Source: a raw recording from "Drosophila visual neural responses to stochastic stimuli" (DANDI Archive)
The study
The authors alter ion channel expression in single cell types of the fly's motion-detection circuit and ask how the timing of excitatory and inhibitory inputs sets speed tuning. Direction-selective T4 cells receive excitation from Mi1 and Tm3 and inhibition from Mi4 and the amacrine cell CT1.

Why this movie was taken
It is one of many recordings made to measure visual responses of individual cell types in manipulated and control flies; it was not chosen for what it shows and may be uneventful. A living female Drosophila is imaged by two-photon microscopy (930 nm) in the optic lobe. Tm3 neurons carry GCaMP6f (brighter when calcium rises); RNAi against the calcium channel cacophony is directed to Mi1, not to the imaged cells. One greyscale fluorescence panel. The session used visual stimuli, but their type and timing in this clip are not stored; horizontal stripes or uniform background flicker are probably stray stimulus light. The clip is an excerpt (raw frames 7965-8744 of 11577), 4 frames averaged into one, about 0.31 s per frame, 0-59.69 s assuming 13 Hz (the series header says 3 Hz). Lightly smoothed, fixed contrast, apparently already motion-corrected (black margins or jumps possible), no bleaching correction. Scale not recorded; orientation may be rotated or mirrored.

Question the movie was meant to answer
Does Tm3 calcium fluorescence change over time during a visual-stimulus session in this genotype, and if so, where and when?

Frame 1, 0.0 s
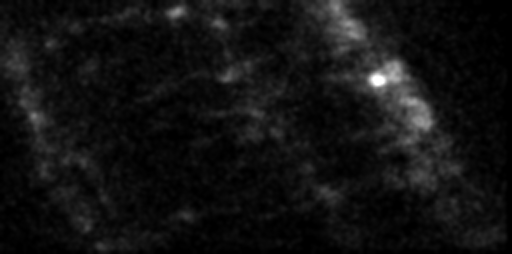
Tm3 neurons carry brightness-increment signals through the fly's optic lobe. Other work shows that each cell body lies outside the medulla and sends a neurite through its layers. The neurite branches at several depths, takes input in layers M1 and M5, largely from the lamina neuron L1, and gives output in M9/10 (PMC6845231) before continuing to the lobula. L1 is thought to release glutamate in the dark and hold Tm3 down, although GABA and parallel routes also help make the response light-selective (PMC6845231). Light relieves that inhibition, so Tm3 depolarises, calcium enters its terminals, and it excites T4 dendrites in medulla layer 10 alongside Mi1. Here the cacophony calcium channel is knocked down in Mi1, so any change in Tm3 would have to be indirect, through shared circuitry, and this clip alone has no control to show it.

GCaMP6f fills a bright, patchy band along one edge of the neuropil and a dimmer band on the opposite side, with faint fibres and scattered spots between. These are probably Tm3 arbor layers joined by their neurites, though which layers cannot be told. The lumps in the bright band may be columnar arbors or terminals. One compact spot there far outshines its neighbours, reflecting high calcium, dense indicator or a thick process. A single frame cannot separate resting fluorescence from activity, so it serves as the reference.

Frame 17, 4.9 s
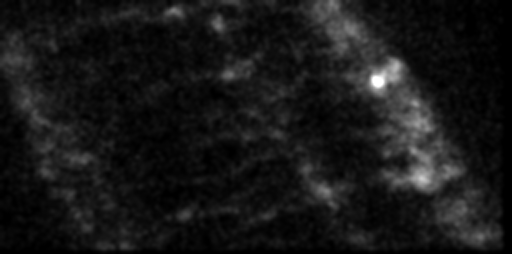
Tm3 neurons in the lower columns probably raised their calcium sharply between 4.6 and 4.9 s, while those further up the band changed much less. Their arbors in the lower part of the bright band, dim and variable until 4.6 s, about double in brightness within one frame. A patch between the two bands, roughly in line with them along the faint neurites, nearly doubles too, and the thin fibres leading toward it brighten. That pattern would fit calcium rising at several depths in the same columns. A lowest group at the far end of the bright band also doubles at 4.9 s. It had already brightened alone at 1.2-1.5 s and faded by 4.0 s, so neighbouring groups rise together at some moments and separately at others.

Tm3 is retinotopic, so light increments in different parts of the visual field could explain this, but the stimulus is unknown. Slight tissue movement in depth could also mimic it. The compact spot stays bright almost throughout, so it probably reflects dense indicator or persistently high calcium rather than a response.

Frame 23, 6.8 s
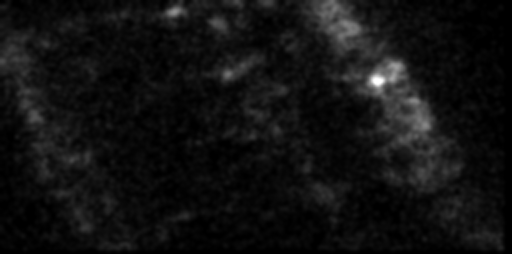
The Tm3 columns that lit up by 4.9 s now lose their calcium signal in two steps over about two seconds. Arbors in the lower bright band are still bright at 5.2 s, lose roughly a third of their signal by 5.5 s, hold a plateau until about 6.2 s and sink to a weak haze by 6.8 s. The patch between the bands and the thin fibres near it fade over the same period, and the lowest group falls further, back to its level at the start of the clip. This shared rise and fall strengthens the idea that these are different depths of the same columns, though a small shift in depth could still contribute.

Arbors around the compact spot keep much of their signal, and those at the band's upper end hold their level, so bleaching cannot explain the local loss. The steep first step is fast enough for GCaMP6f after excitation weakens, and the plateau suggests that some drive persists until about 6.2 s. Renewed L1 inhibition as local light dims is one possible cause, but the stimulus is unknown.

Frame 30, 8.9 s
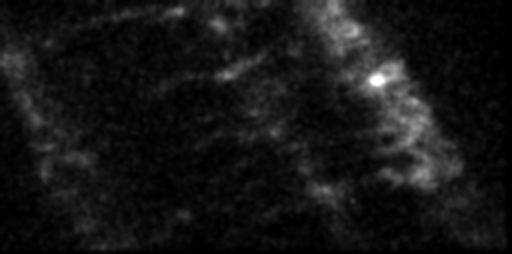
Tm3 arbors along nearly the whole bright band above the lowest group gain signal, probably because a second bout of excitation reaches many columns, with some movement in depth possible. The lower arbors stay weak through 8.3 s and are about 65% brighter by 8.9 s. The patch between the bands, in line with them, also brightens. The upper end of the band has been climbing since about 6.8 s and gains roughly 30%, the arbors below the compact spot brighten, and the spot itself does too. The opposite band changes little.

The lowest group, which doubled at 4.9 s, stays at its resting level, so the second bout does not engage the same set of columns as the first. Receptive fields seeing different parts of the visual field could explain that.

The rise begins roughly four seconds after the previous one, but two rises do not establish a rhythm. Bleaching cannot explain the recovery. Fine processes also look crisper and some thin fibres reappear, which could come from more calcium in the neurites or from the tissue returning to a slightly different depth. Nothing here isolates an effect of the Mi1 knockdown.

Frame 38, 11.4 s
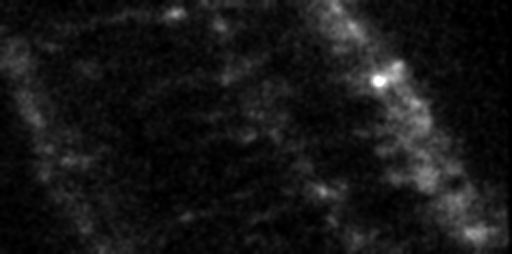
The lowest Tm3 group, at the far end of the bright band, raises its calcium again, about ten seconds after its first rise at 1.2-1.5 s. Its arbors sat at their resting level from about 7 to 9.5 s, crept up slightly, and then more than double within one frame between 11.1 and 11.4 s. The lower band next to it regains the brightness it had at 8.9 s, and the patch between the bands brightens too. The upper and opposite bands gain more modestly. Brightening at two depths of the same columns fits a local light increment exciting Tm3, which is retinotopic, though the stimulus is unknown.

The lower columns were already dimmer at 9.2 s and recovered unevenly from 9.8 s onward. Their drop after 8.9 s is too quick to support the earlier contrast between an abrupt rise and a slow loss. The oblique fibre between the bands fades by 10.5 s, so part of these changes may reflect tissue moving in depth. Depth alone would have to restore the same group's arbors abruptly, which makes calcium entry the better reading.

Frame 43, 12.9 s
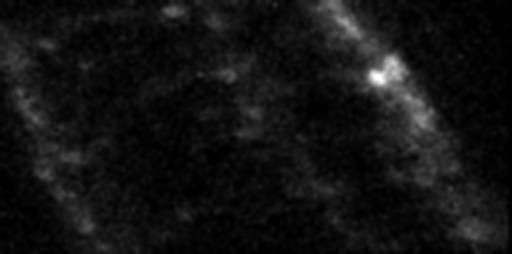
The Tm3 columns at the low end of the band lose signal in stops and starts, while the lowest group keeps more calcium than at rest. The lower arbors weaken unevenly, with a dip at 12.0 s and partial recovery at 12.3 s, and are a diffuse haze by 12.9 s. The patch between the bands, in line with them, fades mostly by 12.0 s. The lowest group falls by over 40% by 12.0 s, returns by 12.3-12.6 s and dims again at 12.9 s, yet never drops to the level it held from 7 to 9.5 s. The opposite band holds its raised signal and the process beside the compact spot brightens, so bleaching or a general loss of excitation is unlikely.

Rapid reversals within a maintained rise could be repeated light increments reaching the same columns, since GCaMP6f in Tm3 can climb within one frame and lose much of the gain in the next two. The changing process beside the spot also allows for a small tilt or depth shift.

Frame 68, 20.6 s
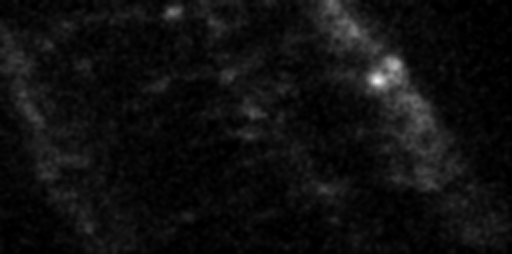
The lowest Tm3 group ends its second bout of raised calcium and then rests. Its arbors stay above their resting level until 16.3 s, fall to it by 16.9 s and stay there through 18.8 s, with only a slight lift by 19.4 s. The bout lasted about five seconds from its steep rise and was followed by about five quiet seconds, much like the earlier sequence from 1.2 to 11 s. In other flies of the same dataset, including controls, Tm3 signals also rise and fall in roughly ten-second cycles, so a repeating stimulus is the likely source.

The lower columns follow only partly. They are bright at 15.4 s, fade with the lowest group, then recover within one frame at 18.5 s and peak at 19.1-19.4 s before fading by 20.3 s. That second rise takes in the whole bright band above the lowest group and comes about ten seconds after a similar one at 8.9 s.

At 16.9-18.2 s the opposite band, the intermediate patches and the compact spot dim as well, so a shared fall in excitation or a change in focus contributes. The spot recovers by 19.1-19.4 s, so it is less steady than I suggested earlier. Thin fibres visible at 14.2 s soon fade, which leaves some movement in depth possible.

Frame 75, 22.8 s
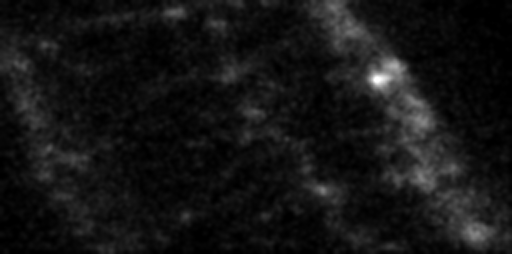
The lowest Tm3 group begins its third bout of raised calcium, close to the expected ten seconds after the second. Its arbors rest until about 21.2 s, brighten by 21.5-21.8 s, slip back, and then double within one frame between 22.5 and 22.8 s. The lower-band columns next to them rise at the same step, and the patch between the bands, roughly in line with them, brightens too, while the upper band changes little. Shared excitation of neighbouring columns, for instance from a local light increment, would fit.

The lower-band arbors also rose briefly from 21.2 s and weakened by 22.2-22.5 s, so both groups show a small early rise before the larger one. The timing supports a drive repeating every ten seconds better than the four-second spacing suggested earlier.

Movement still contributes some uncertainty. An oblique fibre sharp at 22.5 s is lost at 22.8 s as the opposite band blurs, so a depth shift may have exaggerated the last step, but it does not explain why the lowest group keeps returning on schedule.

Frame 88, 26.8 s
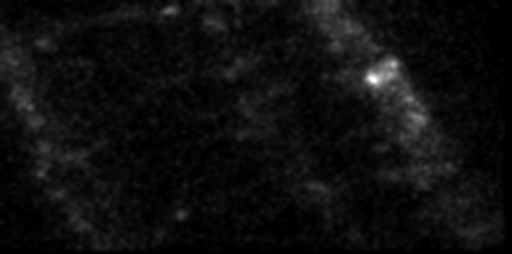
The lowest Tm3 group stays active for about five seconds and then returns to rest, ending its third bout. Its arbors fluctuate from 22.8 to 26.2 s, with a dip at 24.0 s and partial recoveries at 24.3-24.6 and 25.2 s, and reach only a haze by 26.8 s. The lower-band arbors dip at 24.0 s, brighten at 24.3 s and again from 25.2 to 26.2 s, and then fade within two frames. The patch between the bands rises and falls at nearly the same moments, as expected if it is another depth of those columns.

Such ups and downs within a bout could follow changing light in the columns' receptive fields. The bout's end, like those near 6.5 and 16.5 s, suggests that the drive stops after about five seconds.

The opposite band sharpens and brightens around 24.3-25.2 s, so bleaching is unlikely. At 26.8 s, however, the upper band, the intermediate row and the compact spot are dim too, and a black correction margin grows late in the interval, showing that the brain drifted. Some of the final loss may therefore be a change in focus.

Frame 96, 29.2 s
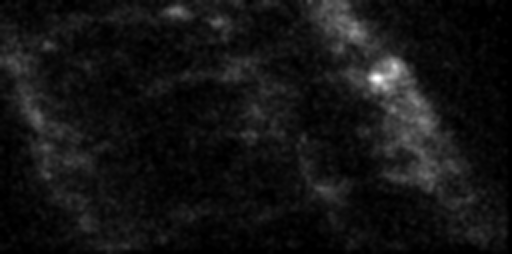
Tm3 arbors over most of the bright band regain signal in two steps while the lowest group rests, probably part calcium rise and part movement in depth. The lower arbors are weakest at 26.8-27.1 s, brighten by 27.7-28.0 s, dim at 28.3 s, then recover by 28.9 s and are brightest at 29.2 s. The upper band gains at least as much in the first step and less in the second. The lowest group stays near its resting level, as in the quiet stretches after its earlier bouts, so any added excitation has not clearly reached those columns.

This band-wide rise without the lowest group comes about ten seconds after the one at 19.1 s and twenty after that at 8.9 s. A recurring weak excitation of these columns could account for it.

The thin fibres crossing between the bands, probably Tm3 neurites, sharpen at 27.7 and 28.9 s along with the middle patch, but fade at 28.3 and 29.2 s. Shared sharpening fits tissue moving through the focal plane, though calcium filling the neurites would also make them stand out. At 29.2 s the lower arbors stay bright while the fibres blur. The process beside the compact spot also turns from a solid lobe to a ring-like outline, which probably means a different depth is being imaged.

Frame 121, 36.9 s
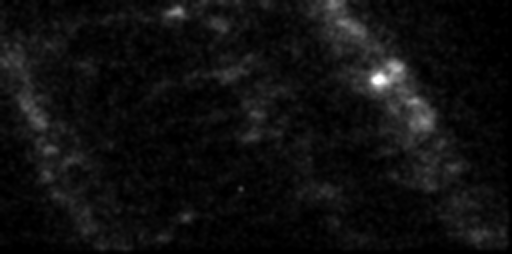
The lowest Tm3 group goes through a fourth bout of raised calcium, again about ten seconds after the previous one. Its arbors rest until 30.8 s, lift slightly from 31.1 s, brighten clearly at 32.3 s, fluctuate at up to twice their resting level until 36.6 s and are close to rest by 36.9 s. Four bouts of about five seconds, separated by about five quiet seconds, make a repeating stimulus the best explanation.

The lower bright-band columns peak at 29.5 s with the rest of the band, drop by 30.2-30.5 s, recover in part from 31.1 s, peak near 34.2 s and are a haze by 36.9 s. Their last loss coincides with the end of the bout, as if local excitation were withdrawn from neighbouring columns together.

The 30.5 s dip also dims the opposite band, the compact spot and the middle patch, so movement in depth or a shared fall in excitation fits better than a local event. By 36.9 s the opposite band has lost less of its signal than the lower columns, and the arbors just below the spot stay bright, which argues against bleaching or uniform defocus. At 34.5 s the patch and its curved fibre reappear much as at 29.2 s.

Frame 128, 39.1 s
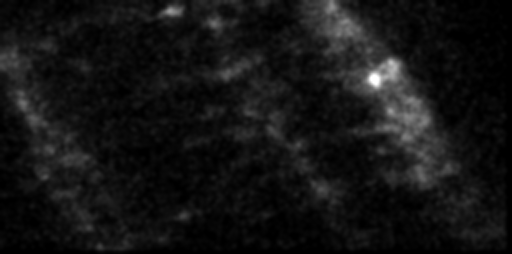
Tm3 columns in the bright band above the lowest group regain signal in two steps, probably through some calcium rise combined with movement in depth. The lower arbors are dimmest at 37.2 s, brighten within a frame by 37.5 s, slip back by 38.2 s, then recover gradually and are bright again at 39.1 s. The upper band and the arbors below the compact spot gain too, so the rise is not confined to the lower columns. The lowest group remains a haze, as expected in the quiet half of its ten-second cycle. Similar rises without it came about ten, twenty and thirty seconds earlier.

Roughly parallel neurites between the bands sharpen from 38.2 to 38.8 s and mostly fade at 39.1 s, when a different short fibre appears where it meets the bright band. This exchange of fibres suggests that the imaged depth is changing, although the compact spot stays bright.

The middle patch now extends into a broken row of arbors running roughly parallel to the bright band, clearest at 38.8-39.1 s. The row is probably an intermediate Tm3 arbor layer spanning several columns, so I treated the patch too narrowly as belonging to one group.

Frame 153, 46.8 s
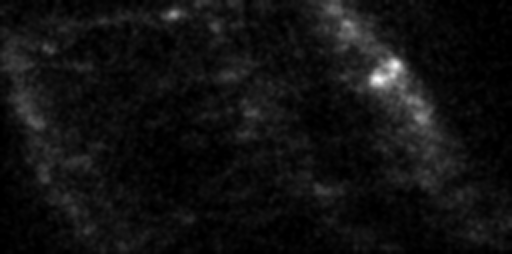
The lowest Tm3 group has its fifth bout of raised calcium, starting about ten seconds after the fourth. Its arbors rest until 41.5 s, nearly double within one frame at 41.8 s, peak at 42.2 s, and keep fluctuating, with further peaks at 43.1, 44.0 and 45.8 s, before returning to rest by 46.8 s. A compact arbor or terminal at the group's far end is brightest at the peaks. At the start of the bout the lower columns, the patch in line with them and the opposite band brighten too, which fits excitation reaching several depths of the medulla and, more weakly, neighbouring columns.

Before this, the band above the lowest group peaked at 39.7-40.0 s, including the arbors below the compact spot and the intermediate row, and dropped by 40.3 s. The lower arbors then held a moderate, uneven level, with rises at 41.8 and 45.8 s, and are a diffuse haze by 46.8 s as the bout ends.

Movement limits finer readings. The compact spot broadens at 43.1 s, and by 46.8 s the process beside it is a solid lobe as bright as the spot itself, so the imaged depth has probably changed. The persistently bright spot and upper band argue against bleaching as the main cause.

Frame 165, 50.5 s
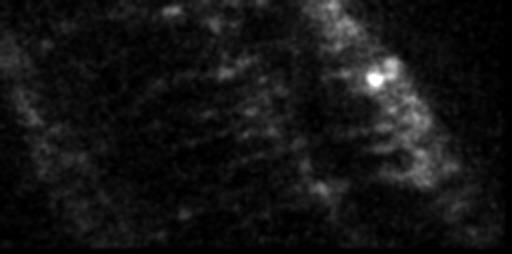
Tm3 columns in the lower bright band regain signal late in this interval, probably through a calcium rise mixed with a change in imaged depth. Their arbors are a haze through 47.4 s, strengthen slightly at 47.7-48.0 s, are dimmest at 49.2 s, and then rise to clearly bright by 50.2-50.5 s. The upper band, the arbors below the compact spot and the patch in line with the lower columns brighten too. The lowest group stays at rest, as in the quiet half of its ten-second cycle, so any added excitation again stops short of those columns. This is roughly ten seconds after the similar rise at 39.7-40.0 s.

At 50.5 s several roughly parallel fibres extend inward from the lower arbors, and the intermediate row is distinct, with fibres running the same way. These are probably neurites of neighbouring Tm3 cells, one set per retinotopic column, linking arbors at different depths of the medulla.

Calcium could rise along whole columns together, but the opposite band grows dimmer and more diffuse, which points to tilt or depth drift. The compact spot brightens from 48.3 s, the process beside it is unusually bright until 49.2 s and then dims, and black correction margins switch sides, which also indicates movement. This rise is therefore weak evidence for a visual response on its own.

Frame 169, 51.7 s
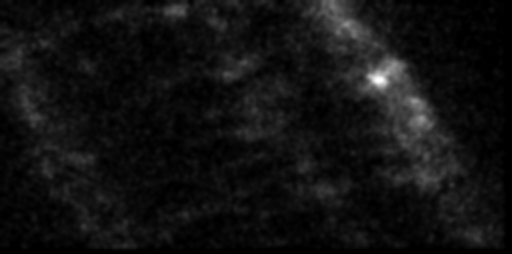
The Tm3 columns of the lower bright band lose the signal they had just regained, and most of the loss comes within one frame, so tissue moving in depth probably explains much of it. Their arbors and the parallel neurites extending inward are distinct at 50.5 s. By 50.8 s the arbors are clearly dimmer and the neurites almost gone, and a slower fade leaves a haze by 51.7 s. The intermediate row dims and blurs over the same period.

Calcium clearance could contribute to the arbor loss, since GCaMP6f can decay appreciably in a few hundred milliseconds. It explains less well why one thin neurite reappears briefly at 51.4 s, or why the compact spot changes outline as the process beside it becomes diffuse. Arbors just below the spot keep more signal and the opposite band changes little, so neither bleaching nor a population-wide loss of excitation is likely. This quick reversal further weakens the calcium-rise reading at 50.5 s.

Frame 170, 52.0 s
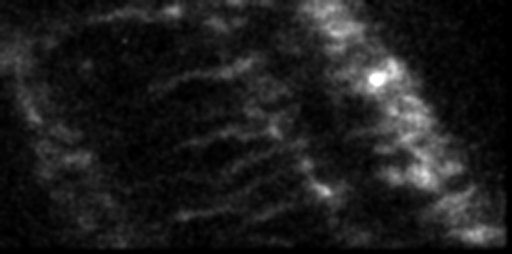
Tm3 cells across all the imaged columns gain signal within one frame, most likely because calcium rises through the whole population at the start of a new stimulus cycle. The lowest group more than triples, the lower bright band and the patch in line with it more than double, the upper band gains nearly 80%, and the opposite band about 45%. At least four roughly parallel neurites stand out at once, revealing the columnar arrangement.

The timing fits. The lowest group's earlier bouts began near 1.2, 11.1, 21.5, 31.1-32.3 and 41.8 s, so another was due at about 52 s. A wide-field light increment could relieve L1 inhibition in many columns together. In a control fly of the same dataset, light steps make Tm3 arbors and neurites brighten and stand out just as crisply within one or two frames, so sharp fibres do not require a depth shift.

A change in depth would be expected to trade some structures for others, whereas nearly everything here brightens in place. Some movement cannot be excluded. The earlier cycle onsets were much weaker outside the lowest group, so either this stimulus was stronger or the fly's state had changed.

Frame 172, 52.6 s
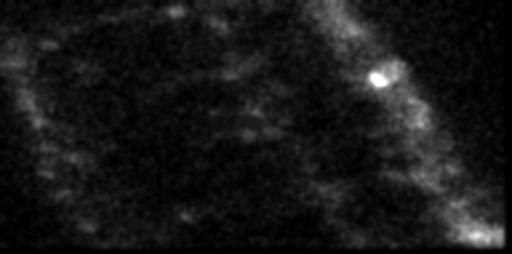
Most Tm3 columns lose the calcium they gained at 52.0 s with the time course expected of a brief transient, while the lowest group climbs further. The upper and lower bands keep about a third of their gain 0.6 s after the peak, and the patch between the bands keeps less. In a control fly of the same dataset, Tm3 also keeps about a third of its response 0.6 s after a light step's peak, even though the light stays on. A transient response to a light increment followed by calcium clearance therefore explains this fall well. The parallel neurites fade with their arbors, as they should if calcium rather than focus made them visible.

The lowest group dips slightly at 52.3 s and then reaches its highest signal of the clip so far at 52.6 s, becoming a continuous bright patch. A further light increment in those columns' part of the visual field is the likely cause. The opposite band keeps most of its gain, so its calcium or indicator behaves differently from the bright band's.

The compact spot looks stretched at 52.6 s and arbor outlines blur, so a little movement may add to the change, but it is not needed to explain the main decline.

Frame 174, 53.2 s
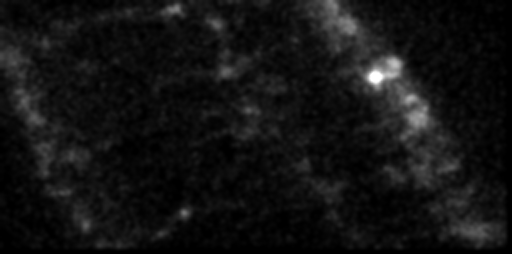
The lowest Tm3 group now loses most of the calcium it gained, at a rate that fits clearance after a brief light response. Its arbors lose about half of their gain by 52.9 s and more by 53.2 s, but still hold nearly twice their resting signal. Some drive to these columns therefore probably continues, as in the later part of their earlier five-second bouts.

The arbors just below the compact spot resolve into separate bright lumps at 52.9 s and remain so, while the lower band between them and the lowest group falls back to its level before 52.0 s. Differing local light could drive neighbouring columns in opposite directions. The spot also becomes rounder, the process beside it forms a distinct lobe, and a curved, probably Tm3, fibre emerges near the far end of the opposite band. These new outlines suggest some tilt or depth drift in addition to the calcium change. The opposite band persists, which argues against bleaching.

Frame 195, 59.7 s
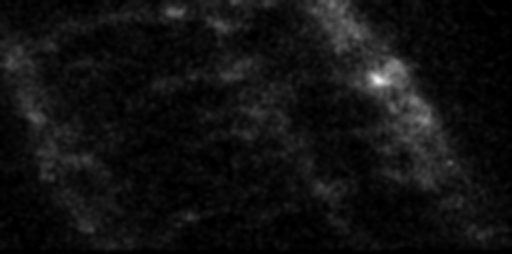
The lower Tm3 columns show one more calcium rise, and then the population settles into the quiet half of its cycle. Between 54.5 and 54.8 s the lower arbors brighten by about half within one frame. The lowest group and the patch in line with them rise too, and the opposite band peaks at 55.1-55.4 s. The lower arbors have faded by 55.7 s and the lowest group reaches rest by about 56.6 s, so this bout again lasts close to five seconds from its start at 52.0 s.

The lumps below the compact spot stay distinct through 55.4 s, then merge into a broad haze by 57.5-58.5 s. The lower arbors dip at 56.6 s, recover modestly at 57.5 s as parallel neurites sharpen, and are dim again by 58.8-59.7 s. The compact spot weakens from 56.6 s and is elongated by 59.7 s, so some drift in depth probably adds to the loss.

Across the clip, Tm3 fluorescence changes most regularly in the lowest group, which repeats five-second bouts about every ten seconds. Stray light outside the tissue also flickers more during these bouts, so they are probably visual responses. Without a matched control comparison, an effect of the Mi1 knockdown cannot be established.

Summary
Tm3 neurons carry brightness increments through the medulla. In other work, light relieves inhibition driven by L1, with GABA also involved (PMC6845231), Tm3 depolarises, and its terminals help excite T4. Here, GCaMP6f reveals a bright arbor band, a dimmer opposite band and an intermediate arbor row, with thin, probably Tm3, neurites between them.

The lowest Tm3 group follows a regular cycle. Its signal is raised for about five seconds from roughly 1.2, 11.1, 21.5, 31.1, 41.8 and 52.0 s and rests for about five seconds between bouts. In every cycle its mean is 1.6-2.2 times higher in the bout than in the rest. The opposite band rises in the same phase by 6-19%, and the nearby lower columns by 7-32%. Within bouts the signal fluctuates, with sharp rises such as those at 4.9, 11.4, 22.8 and 54.8 s. The rest of the bright band follows this cycle poorly. It tends to peak late in the lowest group's rest, near 8.9, 19.1, 29.5, 39.7-40.0 and 50.5 s.

At 52.0 s nearly all columns and their neurites brightened in one frame, then lost about two thirds of the gain in 0.6 s over most of the bright band, as Tm3 does after a light step in a control fly. The lowest group peaked at 52.6 s. Changes in the spot's outline and the correction margins show some movement, which probably contributes to the weaker fluctuations.

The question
Yes: Tm3 fluorescence changes over time, most clearly in the lowest columns and in a ten-second cycle. Stray light outside the tissue flickers more in the same five-second windows, and flies of other recordings, including controls, show a cycle of about the same length, so a repeating visual stimulus is the probable cause. Sideways tissue shifts do not follow the cycle consistently, though a locked depth movement cannot be fully excluded. The lowest group's resting level hardly changes from 7 s to the end, which argues against bleaching. What was shown is unknown. The cycle occurs in control and knockdown flies alike, and stimulus and focus may differ between recordings, so an effect of the Mi1 knockdown cannot be established.

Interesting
1. The lowest group is strongly locked to the cycle, while columns further up the band are locked weakly or not at all. Its receptive fields may lie on the stimulus display while others lie off it. Confidence is high that the difference is real, moderate on the cause. Mapping receptive fields with local flashes would test it.

2. Only the last of six cycle onsets recruited nearly all columns, at 52.0 s. A particularly large light increment, or a change in the fly's state, could explain this. Confidence is high in a calcium transient, low about its trigger. Aligning the stored stimulus and the fly's walking to the recording would decide.

3. The compact spot is usually the brightest structure, and the process beside it changes outline, appearing ring-like at 29.2 s. It could be a thick neurite, an indicator-rich terminal or an off-target cell. Confidence is high that it is unusually bright, low about its identity. A depth stack with a membrane marker, then stimulation, could distinguish these.

